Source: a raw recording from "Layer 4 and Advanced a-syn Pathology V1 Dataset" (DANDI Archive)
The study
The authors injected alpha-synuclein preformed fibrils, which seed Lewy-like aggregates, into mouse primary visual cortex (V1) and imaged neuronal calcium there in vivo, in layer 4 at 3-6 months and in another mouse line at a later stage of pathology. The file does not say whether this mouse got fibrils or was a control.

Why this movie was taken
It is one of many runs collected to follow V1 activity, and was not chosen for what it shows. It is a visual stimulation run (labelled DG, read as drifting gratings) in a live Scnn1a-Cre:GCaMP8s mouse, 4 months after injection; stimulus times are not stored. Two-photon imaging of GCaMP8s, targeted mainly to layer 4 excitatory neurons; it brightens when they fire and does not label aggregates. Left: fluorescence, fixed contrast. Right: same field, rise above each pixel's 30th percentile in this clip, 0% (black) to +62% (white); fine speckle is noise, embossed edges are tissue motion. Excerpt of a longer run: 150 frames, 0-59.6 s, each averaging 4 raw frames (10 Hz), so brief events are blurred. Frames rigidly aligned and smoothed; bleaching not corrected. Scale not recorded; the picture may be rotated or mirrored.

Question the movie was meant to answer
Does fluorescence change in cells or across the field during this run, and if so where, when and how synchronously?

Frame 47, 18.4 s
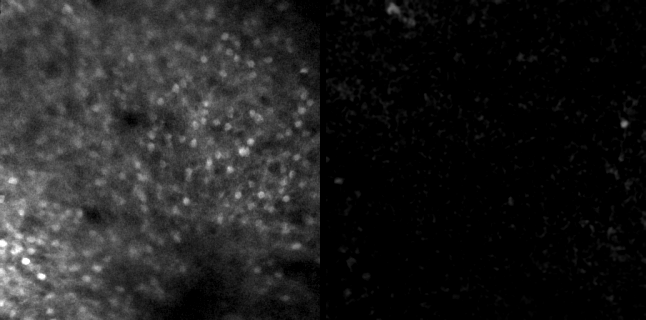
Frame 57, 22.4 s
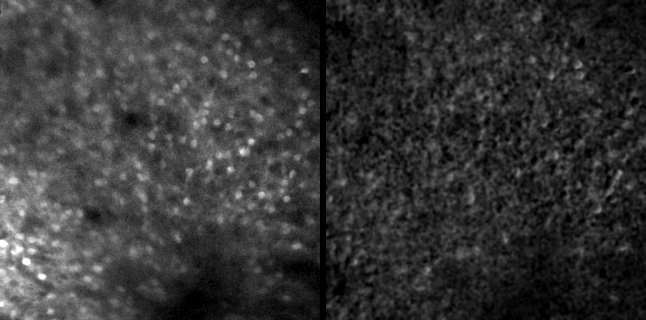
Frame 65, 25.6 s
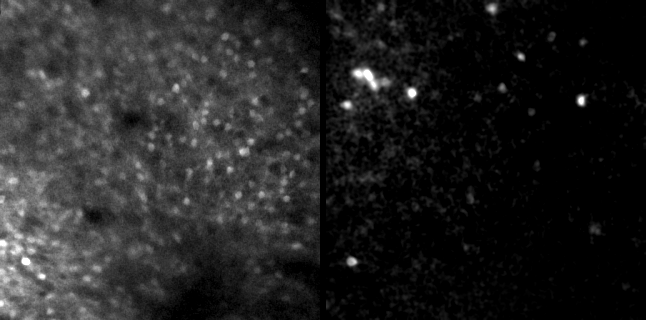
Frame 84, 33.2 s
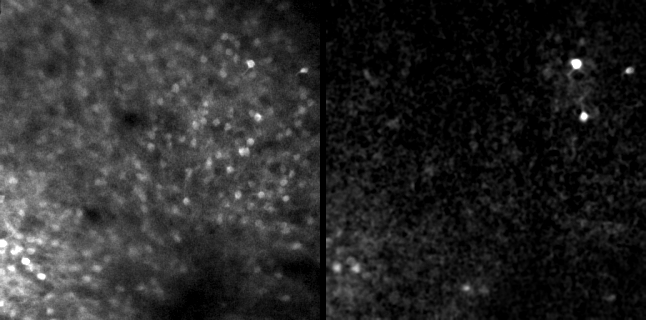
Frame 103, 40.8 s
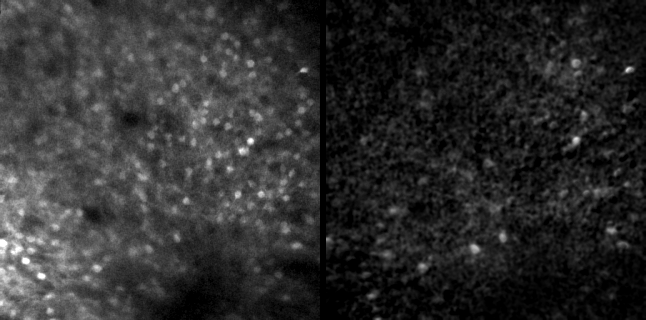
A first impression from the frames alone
Separated neurons light up together and decay in parallel over several seconds, across a neuropil rise that does not re-excite them. At 25.2-25.6 s the cluster, the round neuron and a distant cell-rich soma are all near the top of the range while most neuropil is at baseline. All are dimmer at 27.2 s even though neuropil rises then, faint at 28.8 s, and only traces remain at 30.4 s. Known GCaMP8s clearance after a few spikes is faster than this. Similar tails in distant cells suggest a shared persistent or tapering drive, co-tuning to one long stimulus, or slow clearance after unusually large calcium loads. It is the clearest long ensemble event in the clip. A link to synuclein pathology would be speculation.

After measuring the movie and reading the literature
Scattered neurons flare together and fade slowly
During one two-and-a-half-second stretch about thirteen scattered spots, most of them probably neurons, in a mouse's visual cortex brightened one after another and then faded over a few seconds, but fading this slow is common in the five other movies checked, so it is probably ordinary activity whose trigger is unknown.

First, what cannot be said. Stimulus times, treatment and repeat presentations are missing, so the trigger, tuning and any fibril effect are untested. The one substitute test of a visual drive, periodic neuropil, was negative in this clip (p=0.40).

The event itself is real. At 24-26 s the three cluster parts, the round soma, the distant soma and two further spots rise 47-94% over baseline with noise of 2-4%. In 7 of 7, nothing outside the episode exceeds 18% of the peak. Images stay registered within 0.4 px.

The synchrony is loose but not chance: 15 of 48 strong events, or 13 of 46 with the cluster counted once, peak within 2.4 s, against at most 9 and 8 in 95% of shuffles. Right and central spots come first, the named ones at 24.8-26.0 s. These are detected spots, not segmented cells.

Decay is slow and similar: fitted time constants 1.2-2.6 s in 7 of 7, half-decay 1.7 +/- 0.4 s in the six large events. Published jGCaMP8s half-decay after gratings has a maximum of 0.67 s, and simulated 0.4 s averaging stretches that to at most 1.1 s, so averaging alone did not make the tails. Excerpting matters differently: 60 of 150 s are seen, so 'one event per cell' holds only for the clip. The reader was right that clearance is slower than published.

It is not special to this group across the dataset: 101 of 113 strong events in five other movies have half-decays of at least 1.2 s, and 81 of 113 at least 1.6 s. Within its own movie, however, it is slower than most: 5 of 6 focal events reach 1.6 s against 2 of 7 others. Persistent firing in this group therefore keeps about 15%.

Two statements need correcting. Neuropil around the cluster was still raised at 24.8-25.2 s, and the 27.2 s rise hardly reached it.

Bursts beyond shuffled times occur in 5 of 5 other movies at the loosest threshold, 3 of 5 at the middle and 0 of 5 at the strictest. A month later, in one spontaneous clip of the same field, the named cells do not co-fire, though two cluster parts were hardly visible. A slow sweep is suggested by peak times but fails on half-rise times.

I keep: an ordinary sparse co-activation with slow signals, cause unknown. Coactive V1 ensembles are known (PMC8376248); no source paper was found.

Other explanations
1. Tapering or persistent firing for several seconds, particular to this group (about 15%). For: published jGCaMP8s half-decay after gratings has median 0.14 s and maximum 0.67 s; simulated 0.4 s averaging turns a true 0.67 s into at most 1.1 s, while 5 of 6 focal events are 1.6 s or more; the focal events are slower than others in the same movie. Against: other movies' events are as slow. Deconvolution at raw rate would be needed and was not possible.
2. Fibril-related slow clearance or hypersynchrony (about 3%; untestable: treatment unknown, no aggregate label). Slow decay appears in all four mice opened.
3. Motion, focus or display artefact (about 2%). Against: steady registration and discrete spots in the left panel.
The remaining few percent are unnamed causes. Separately, whether the trigger was the grating, arousal or internal activity is undecided. For stimulus: it is a gratings run, and neuropil rises at the same time. Against: no periodicity in this clip, one event per spot, and bursts also in spontaneous runs at the loose and middle thresholds.

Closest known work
Nearest: PMC8376248 (opened at passages): coactive ensembles in V1 layer 2/3, spontaneous and grating-evoked. Same kind of event; differs in layer and in having many repeats. Left as new: only one more instance, in a layer 4-targeted line, with slower tails.
PMC10060165 (opened at passages): jGCaMP8s in mouse V1 layer 2/3 during gratings. Same indicator and stimulus type; differs in viral delivery, layer, light anaesthesia, 30 Hz, and much shorter half-decay (quartiles 0.059, 0.14, 0.24 s; maximum 0.67 s).
PMC8643497 (opened at passages): fibril-seeded mice, GCaMP6s, somatosensory layer 2/3. Decay kinetics unchanged; correlation raised only with whisking. It cites slower decay in an alpha-synuclein overexpressor, which I did not open.
PMC5519560 (opened at passages): grating-driven V1 neuropil, coherent over at least 200 um. Passages read report no moving front.
PMC7092962 (opened at passages): about 90% of layer 4 neurons respond to gratings.
PMC6971207 (not opened, abstract): longitudinal layer 4 V1 calcium imaging with gratings.

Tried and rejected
Decay unusual for the whole group of 15 against 33 other events in the movie: medians both 1.2 s, p=0.57; focal six p=0.06, chosen after seeing them, with half-times entered by hand (two of the six differ from the measured list). Travelling order by half-rise: not significant. Periodic drive of neuropil: not significant here (p=0.40) nor in rec_16239317 (0.96), though found in rec_16238990 (12 s, p=0.02) and rec_16239338 (4 s, p=0.003), uncorrected for six movies. Same cells a month later: field found (patch match 0.51-0.79, offsets consistent within a few px), no group co-firing: mean pair r 0.11 against all-pairs median -0.03 and 95th percentile 0.54. rec_16238990: best patch match 0.24-0.29, scattered offsets.

